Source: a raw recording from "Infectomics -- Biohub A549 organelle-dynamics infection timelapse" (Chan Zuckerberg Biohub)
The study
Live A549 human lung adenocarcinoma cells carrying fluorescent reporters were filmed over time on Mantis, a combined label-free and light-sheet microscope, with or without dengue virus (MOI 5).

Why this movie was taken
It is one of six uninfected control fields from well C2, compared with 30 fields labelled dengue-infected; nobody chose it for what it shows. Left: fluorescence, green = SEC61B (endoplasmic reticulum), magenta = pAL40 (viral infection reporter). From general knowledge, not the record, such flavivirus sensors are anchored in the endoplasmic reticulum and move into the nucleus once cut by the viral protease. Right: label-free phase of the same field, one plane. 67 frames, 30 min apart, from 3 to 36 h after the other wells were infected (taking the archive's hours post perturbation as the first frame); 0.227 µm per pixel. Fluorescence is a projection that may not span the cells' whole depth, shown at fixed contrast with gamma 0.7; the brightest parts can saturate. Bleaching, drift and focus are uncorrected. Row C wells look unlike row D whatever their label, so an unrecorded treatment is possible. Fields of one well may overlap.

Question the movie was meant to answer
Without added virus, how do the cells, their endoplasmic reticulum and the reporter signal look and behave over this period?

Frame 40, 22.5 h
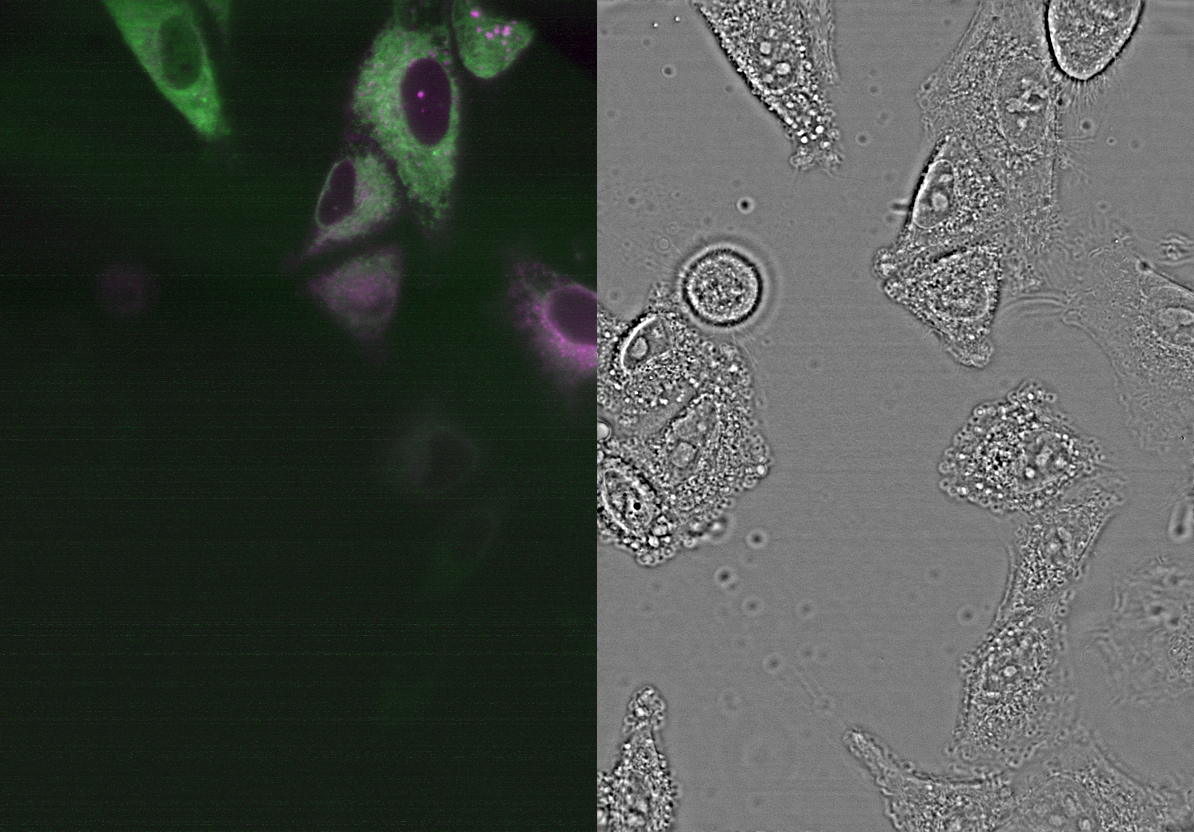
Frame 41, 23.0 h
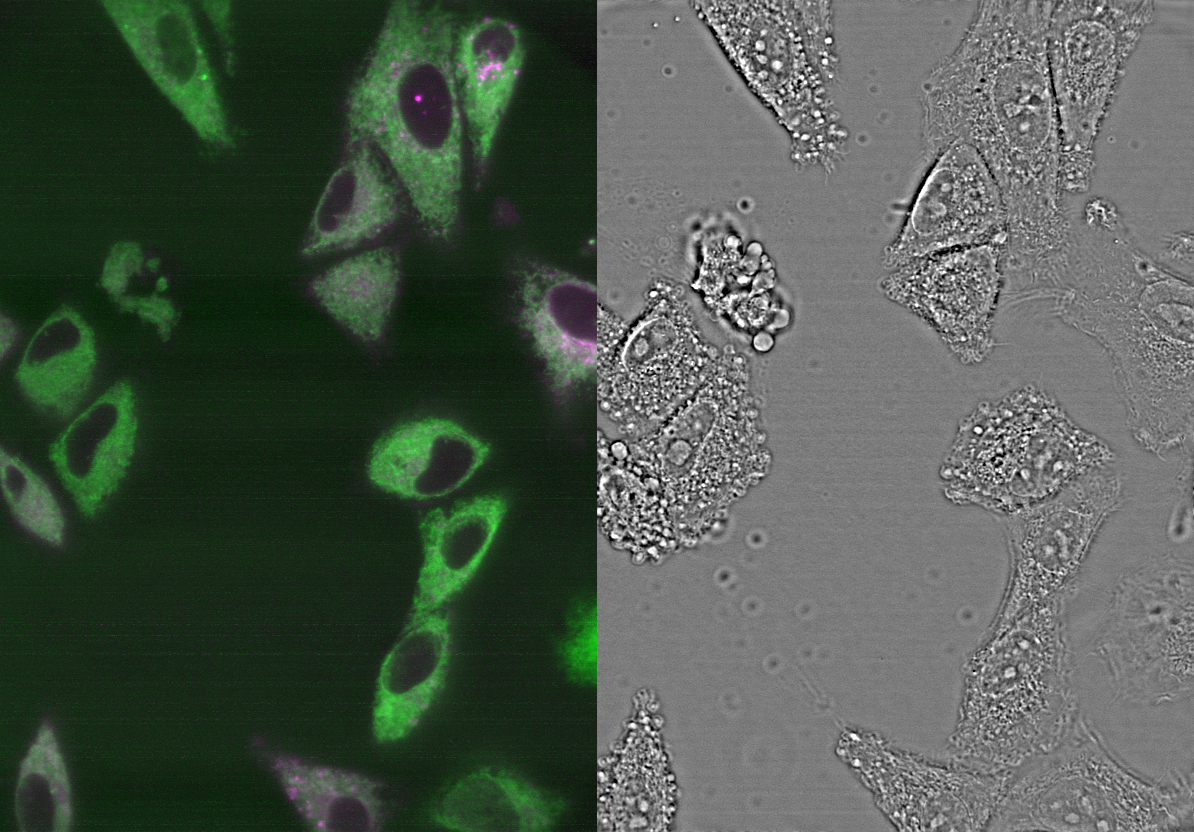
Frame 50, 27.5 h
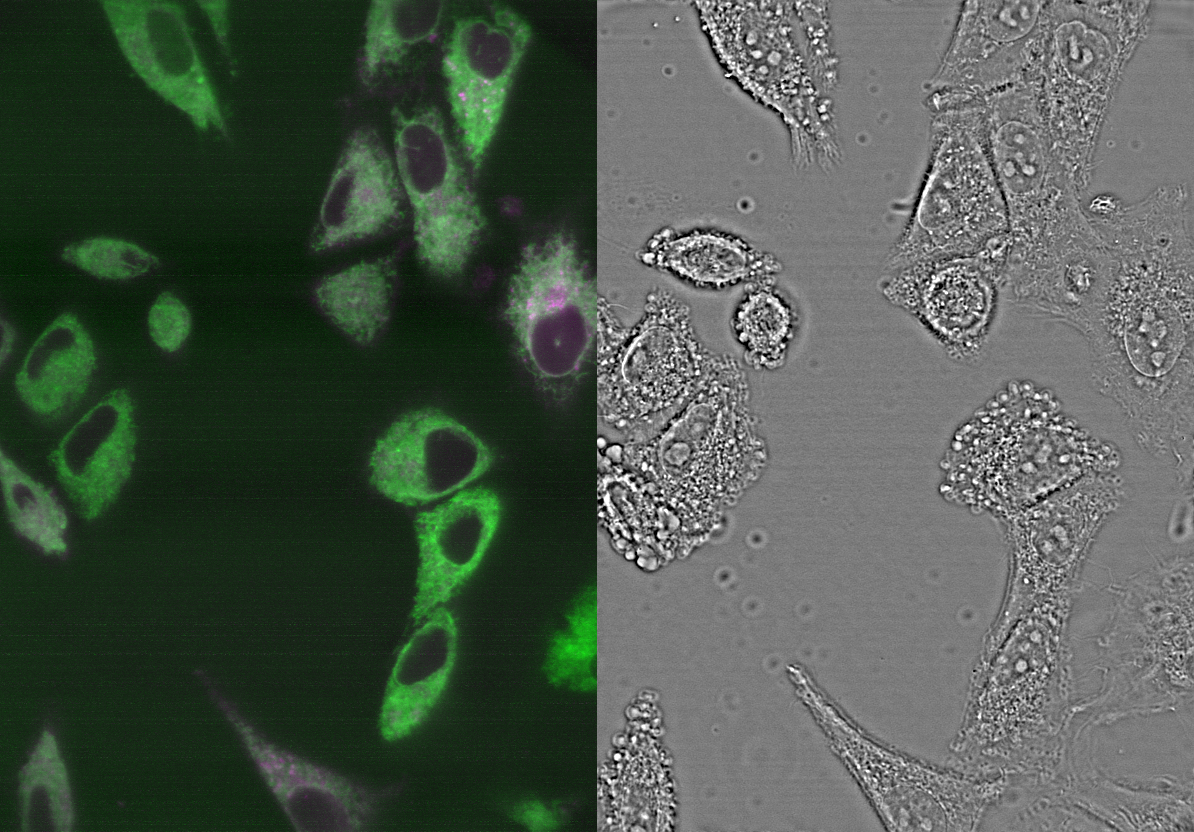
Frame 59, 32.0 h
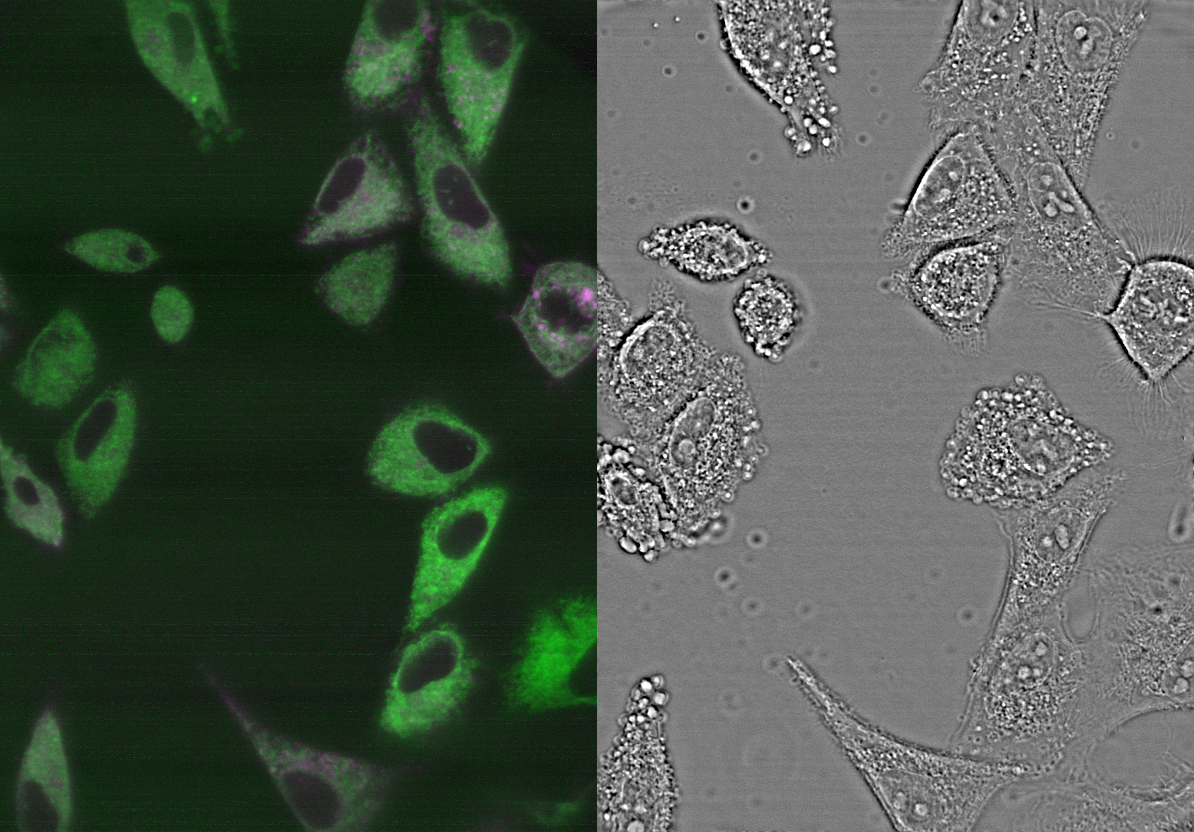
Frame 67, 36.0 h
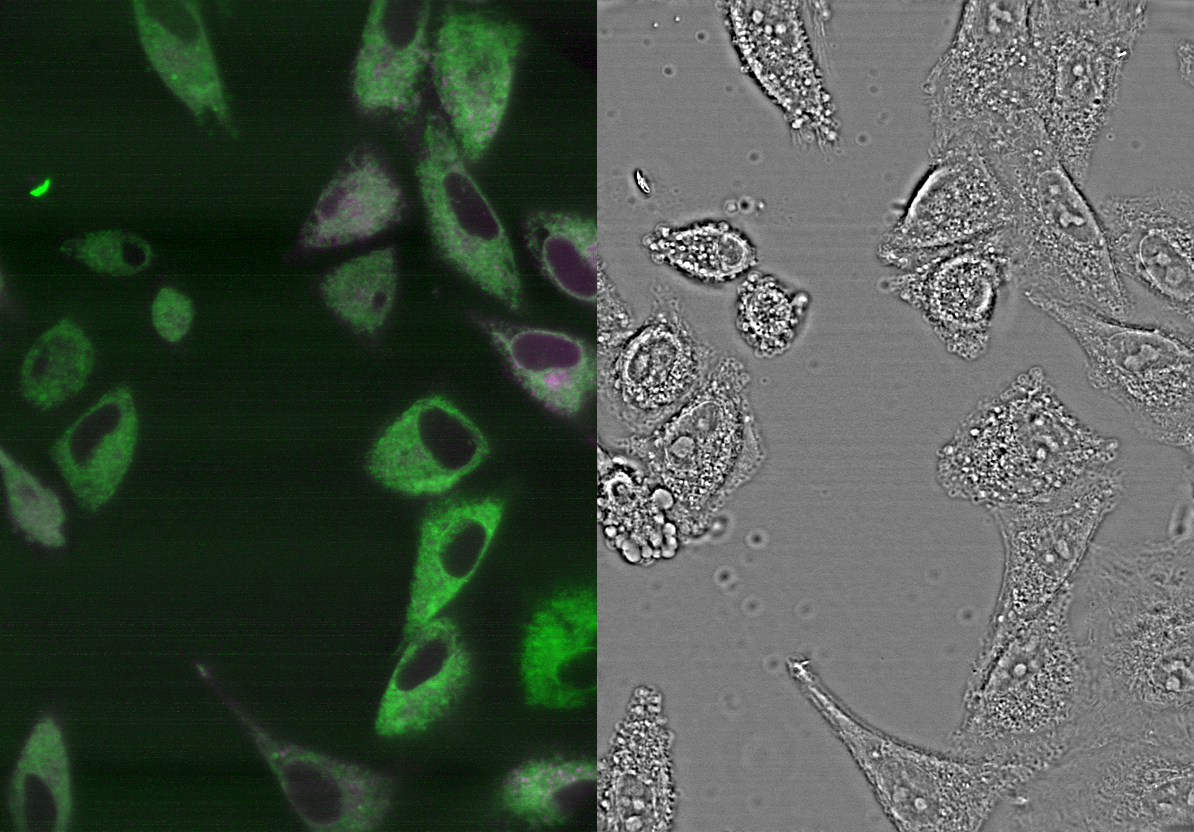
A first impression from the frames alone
One slow, violently blebbing mitosis produces a daughter that never respreads. Seen: the cell is a smooth sphere by 21.5 h and still one at 22.5 h. It is a strongly blebbing two-mass body at 23.0 h and two compact bodies at 23.5 h. One daughter slowly elongates around a small nucleus. The other stays round to 36.0 h with continuous SEC61B and almost never a nuclear opening. Other divisions in the field took about an hour or less, and most daughters flattened within 30 min. Inference: a checkpoint delay followed by missegregation, mitotic slippage with abnormal furrowing, or weak adhesion. A cell that remains compact for 12 h yet keeps its reticulum is neither a normal daughter nor clearly dying.

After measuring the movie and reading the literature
Long-rounded cells gave compact daughters
One lung cancer cell stayed round longer than its neighbours before dividing and both daughters stayed small and compact for 12 hours; in three movies, 3 of 4 such longer-rounded divisions left compact daughters and the fourth pair died, but why is untested.

Untestable here: why. Chromosomes, adhesions and cell death are not labelled and no z-planes are available.

What is seen. The mother is flat at 21.0 h, a sphere at 21.5, 22.0 and 22.5 h, a blebbing two-mass body at 23.0 h and two compact bodies until 36.0 h. The lower daughter's ER hull stays at about 76-115 µm²; four other daughters in the field end near 230-320 µm². The upper one elongates but also stays small.

Timing. I first reported that this mitosis was not slow, because one row-D cell took as long from flat to split. Counting the field overturned that. The focal cell is round for three frames (1.0-2.0 h); 8 of 8 other divisions in the field are round for one (under 1.0 h), and their daughters spread. The first reader was right on this point. The bleb burst, however, is ordinary: row-D cells do it and their daughters flatten, and it is described in print.

Repeat. Across four row-C movies with legible divisions, 3 of 4 with two or more round frames left a daughter compact from birth to the end, and the fourth pair flattened briefly then died. None of 13 with one round frame did. This is a by-eye, post hoc count; only the focal cell and the pair that died are securely longer than one-frame divisions, and the C2 fields are not independent.

Against a purely mitotic cause: a row-D cell with two round frames flattened; 9 of 9 row-D divisions checked flattened; 2 of 13 fast row-C divisions had a daughter that compacted hours later; and another compact cell re-spread. A shared stress or weak adhesion that both lengthens rounding and hinders respreading is my preferred inference. Light, an unrecorded treatment and low density cannot be separated, since row D is also denser.

Could the data processing create it? The missing nuclear opening may be a projection effect in a tall cell; it was seen at frames 42-45 and comes and goes in the analogues. Compactness is visible in the phase image too, so it is not a projection artefact. Frame 40's dropout affects fluorescence only.

The nearest opened paper, PMC7614879, links lost mitotic attachment to altered respreading, and PMC12550545 reviews how long mitosis alters daughter fate. What remains new is the small association between rounding time and lasting compactness, in three sister pairs. No paper accompanies the record.

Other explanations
Mitotic delay with missegregation causing the daughter defect (about 25%). For: 3/4 against 0/13; 1-2 h rounding; small nucleus in the upper daughter. Against: row-D cell with two round frames flattened; no chromosome label; two-frame cells (0.5-1.5 h) overlap in time with one-frame cells (0-1.0 h), so only the focal cell and the C3_0007 pair that died are securely longer.
Mitotic slippage (under 3%). Against: two bodies separate, each with a nuclear opening.
Slow dying (about 10%). For: C3_0007's longest-rounded pair died, and a cell there stayed round from frame 4 to about 33 and died undivided. Against: steady ER in the lower daughter and no fragmentation to 36 h; the upper daughter's ER dims.
Projection artefact (under 2% for the shape, likely for 'no nucleus'): the projection may miss the nucleus of a tall cell, and ER area underestimates thin lamella, but the phase image independently shows compact outlines.

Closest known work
Nearest opened: PMC7614879: oncogenic Ras in MCF10A severs mitotic retraction fibres and stops daughters reoccupying the mother's footprint, mimicked by loss of adhesion. Same: mitotic attachment affects respreading. Differs: respreading there is faster; minutes, not 12 h; no relation to round-phase length. Left as new: the association in row C between longer rounding and daughters compact for at least 12 h.
PMC12550545 (review, passages opened): prolonged mitosis can arrest daughters through p53 and later kill them. Same: mitotic length predicts daughter fate. Differs: arrest, not spreading.
PMC10620154 (passages opened): strong light prolongs mitosis. Differs: a delay of minutes (19.8 to 28.8 min), no severe abnormality.
PMC7423972 (review, passages opened): polar blebs relieve pressure in normal division, as here.
PMC10104879, PMC9106588, PMC3376739: abstracts only; integrin loss at mitosis and RhoB spreading defects.

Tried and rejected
My first reading that the mitosis was of normal length: rejected by the in-field count, 8 of 8 others with one round frame. The claim that the proposed refutation was met: withdrawn, since the compact pairs in other movies also had two round frames. 'Violent blebbing is abnormal': rejected. A first nuclear-opening measure missed holes at the mask edge; the convex-hull version replaced it. Mother-area normalisation failed for most mothers. ER area against phase: a C2_0006 daughter with ER hull near 118 µm² is spread in phase, so ER area alone does not classify spreading. Retraction-fibre texture is confounded by neighbours in D2_0008. C2_0006's bottom-left division left the frame and was not counted for outcome. Late compaction after fast division in 2 of 13 goes against a purely mitotic cause. Round frames were judged by eye at 30 min sampling; several row-D daughters were followed only 1-6 h.

